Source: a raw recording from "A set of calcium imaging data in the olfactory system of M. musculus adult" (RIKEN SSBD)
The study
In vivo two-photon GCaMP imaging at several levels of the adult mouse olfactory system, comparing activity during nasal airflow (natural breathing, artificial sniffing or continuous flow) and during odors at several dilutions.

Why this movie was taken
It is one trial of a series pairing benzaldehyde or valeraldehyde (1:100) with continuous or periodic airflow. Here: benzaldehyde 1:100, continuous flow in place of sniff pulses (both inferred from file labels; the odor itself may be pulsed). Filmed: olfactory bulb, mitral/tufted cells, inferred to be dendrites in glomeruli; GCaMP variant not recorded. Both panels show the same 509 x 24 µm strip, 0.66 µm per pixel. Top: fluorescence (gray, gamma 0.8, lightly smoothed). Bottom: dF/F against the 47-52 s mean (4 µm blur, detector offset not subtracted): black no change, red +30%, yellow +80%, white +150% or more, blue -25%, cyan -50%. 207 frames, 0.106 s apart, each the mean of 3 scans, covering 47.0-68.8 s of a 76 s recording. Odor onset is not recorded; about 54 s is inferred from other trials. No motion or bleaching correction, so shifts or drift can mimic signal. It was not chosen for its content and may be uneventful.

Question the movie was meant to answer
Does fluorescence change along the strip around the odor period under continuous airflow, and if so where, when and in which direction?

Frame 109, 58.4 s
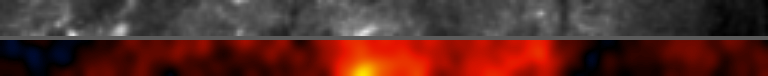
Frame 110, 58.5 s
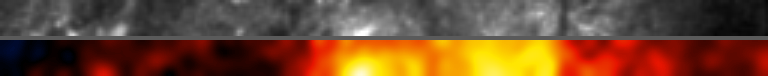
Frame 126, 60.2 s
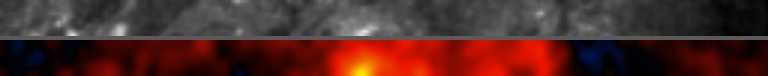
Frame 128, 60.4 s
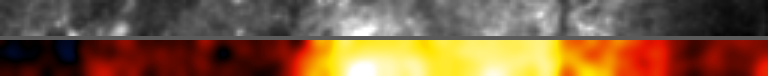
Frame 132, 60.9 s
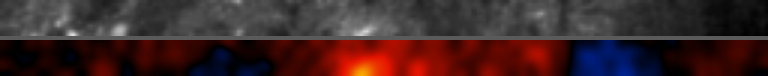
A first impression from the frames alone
Suppression builds between bursts before the train ends, in a moderate responder that is suppressed first and recovers first. Seen: the trough between bursts is still about +30% at 57.7 s, near baseline at 58.4 s, slightly below baseline at 60.2 s and about -10% at 60.9 s, while its peaks shrink. After the last burst it reaches nearly -30% by 61.2-61.3 s, ahead of the stronger glomeruli, and is already shallower by 62.6 s while they remain deep. Inference: the long undershoot is therefore not simply triggered by odor offset. A slow suppressive process, such as adaptation that also removes tonic airflow-driven input, or accumulating inhibition, seems to grow under the pulses and is masked by excitation. Its depth does not follow response strength in any simple way.

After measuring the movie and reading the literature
Between-pulse dips deepen as odor bursts shrink
In one patch of a mouse's smell centre the calcium dips between odor pulses drift down to resting level as the bursts shrink, and a drop below rest that shows fully after the last pulse seems to start during the pulses, though its cause was not tested.

Ten odor bursts, 0.6 s apart, drive this strip of olfactory-bulb neuropil, and most of it then falls about a third below rest for seconds. The first reader saw dips between bursts sink in a patch beyond a dark gap, and inferred a suppression that builds under the bursts. No test of cause is possible here: sensory terminals, inhibition, pulse number and airflow were not varied or recorded.

The sinking is real. In the patch core the dips fall from about +11% to -3%, and frames at matched burst phase fall from +12% to -2.5%; an unresponsive strip stays flat. It repeats in 1 of 1 replicate. But 57.7 s is a burst flank and 60.9 s is after the last burst. Within the train the dips reach rest and are not shown to go below it. Averaging of scans makes dips shallower, so real ones might.

Does the loss start before odor end? Probably. A fit that keeps ongoing signal until the last burst is best in 0 of 16 territory-movies, and synthetic traces show that the fit can recognise that case. Does it build? My two tests disagree. A fixed floor under shrinking bursts predicts the core's dips better than a linearly growing one in 4 of 4 continuous movies, within noise in the 2 benzaldehyde ones. Yet the pulse fit prefers mainly gradual loss in 14 of 16 territory-movies, and the fixed floor leaves a downward trend in 15 of 16. Most of those fits are poor, and a fading sustained excitation would look the same. I judge some growth slightly more likely than not, with shrinking bursts explaining much of the core's trend under benzaldehyde.

The patch falls before and recovers before the two stronger territories in 2 of 2 benzaldehyde trials, though a weaker territory falls as early or earlier. Under valeraldehyde, which drives the patch hard, its lead shrinks to 0.1 s or less and it recovers last in 2 of 2. So the order depends on the odor, not only on the patch. Recovery time rises with response size over 16 values that are not independent (r=0.72); a weak territory that recovers slowly speaks against a general rule.

What is lost is probably airflow-driven: in 2 of 2 periodic trials the first post-odor sniff response is missing and the second small while the rhythm continues. Receptor adaptation, silent sensory axons and local inhibition are all untested.

Nearest opened paper: PMC8059884, adaptation and reduced excitatory drive over repeated inhalations. New here is only the timing of the hidden floor in one field of view. The probable source paper could not be opened.

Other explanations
1. Suppression growing strongly pulse by pulse (first reader). For: 14 of 16 pulse fits, 15 of 16 residual trends. Against: fixed floor better in C in 4 of 4; C dips flat in 2 of 2 periodic trials. About 0.4 as main account of the C dips. 
2. Purely offset-triggered loss. Against: best in 0 of 16. In 4 of 16 (A and B, valeraldehyde) it still beats 'all lost at once'. Assumes linear bursts of fixed shape; GCaMP non-linearity is not modelled. About 0.1. 
3. Fading sustained excitation or slow indicator kinetics, with no inhibition. Not separable here. About 0.3, overlapping with the others. 
4. Bleaching, drift or focus. Against: flat control strip, tiny shift, recovery, repeats. Below 0.03; no calcium-insensitive channel. 
5. Airflow change at odor end. Against: the pulse grid continues in 2 of 2 periodic movies, with the first post-odor sniff response absent, the second strongly reduced, then regrowth. One missed pulse at valve switching is possible. About 0.1. 
6. Out-of-focus light from neighbours into C: not excluded.

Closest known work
Nearest opened: PMC8059884 (passages), glutamate and calcium imaging of mitral/tufted dendrites over repeated inhalations. Same: adapting and suppressive responses; suppression usually with reduced glutamate, ascribed among others to OSN adaptation or receptor-level inhibition. Left as new: estimating when the below-rest floor starts within a pulse train under continuous flow, and its change of recovery order with odor (one field).
PMC6597857 (passages): artificial inhalation; suppression visible only when ongoing activity is high. Differs: 0.25 Hz.
PMC5719977 (passages): mitral cells adapt over 40 s odor; no undershoot in passages read.
PMC8474650 (passages): adaptation in bulb output; no below-baseline passage found.
PMC13116878 (passages): glomerulus-specific basal activity partly airflow-driven.
PMC4585128 (abstract only): habituation reflecting reduced peripheral input.
Patterson et al. 2013 PNAS, odor 'afterimage': seen only as a reference, a lead.

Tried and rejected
A check returned no output; a check gave inconsistent nested fits because negative amplitudes were discarded; a check had a syntax error. Only the non-negative fits are relied on. Their chi-squares shift a little with the grid (C, movie 48: 91 or 95 for the full ramp, 93 or 81 for all lost).
Against my reading: 15 of 16 residual trends downward; 14 of 16 pulse fits prefer gradual loss; C's last decay at the usual lag is somewhat below earlier dips (ratio 0.26 vs 0.28-0.34 in movie 48; 0.22 vs 0.29-0.34 in 49), as growth would give. C keeps a small lead under valeraldehyde (zero crossing 0.45 s vs 0.47-0.56 s). E, weak after its first burst, recovers slowly under benzaldehyde (half-recovery 6.3 and 4.4 s), against 'weak recovers early'; A recovers alike for both odors.
Processing: 3-scan averaging (0.106 s against a 0.60 s cycle) makes dips shallower, and blur mixes neighbours, so real dips could lie below rest. Neither should create a trend; phase-matched frames exclude aliasing. The excerpt holds the whole train but not full recovery. Colour depths are understated (offset kept); colour clips at +150%; up to 17% of C pixels clip on gray in movie 48, none in 49.

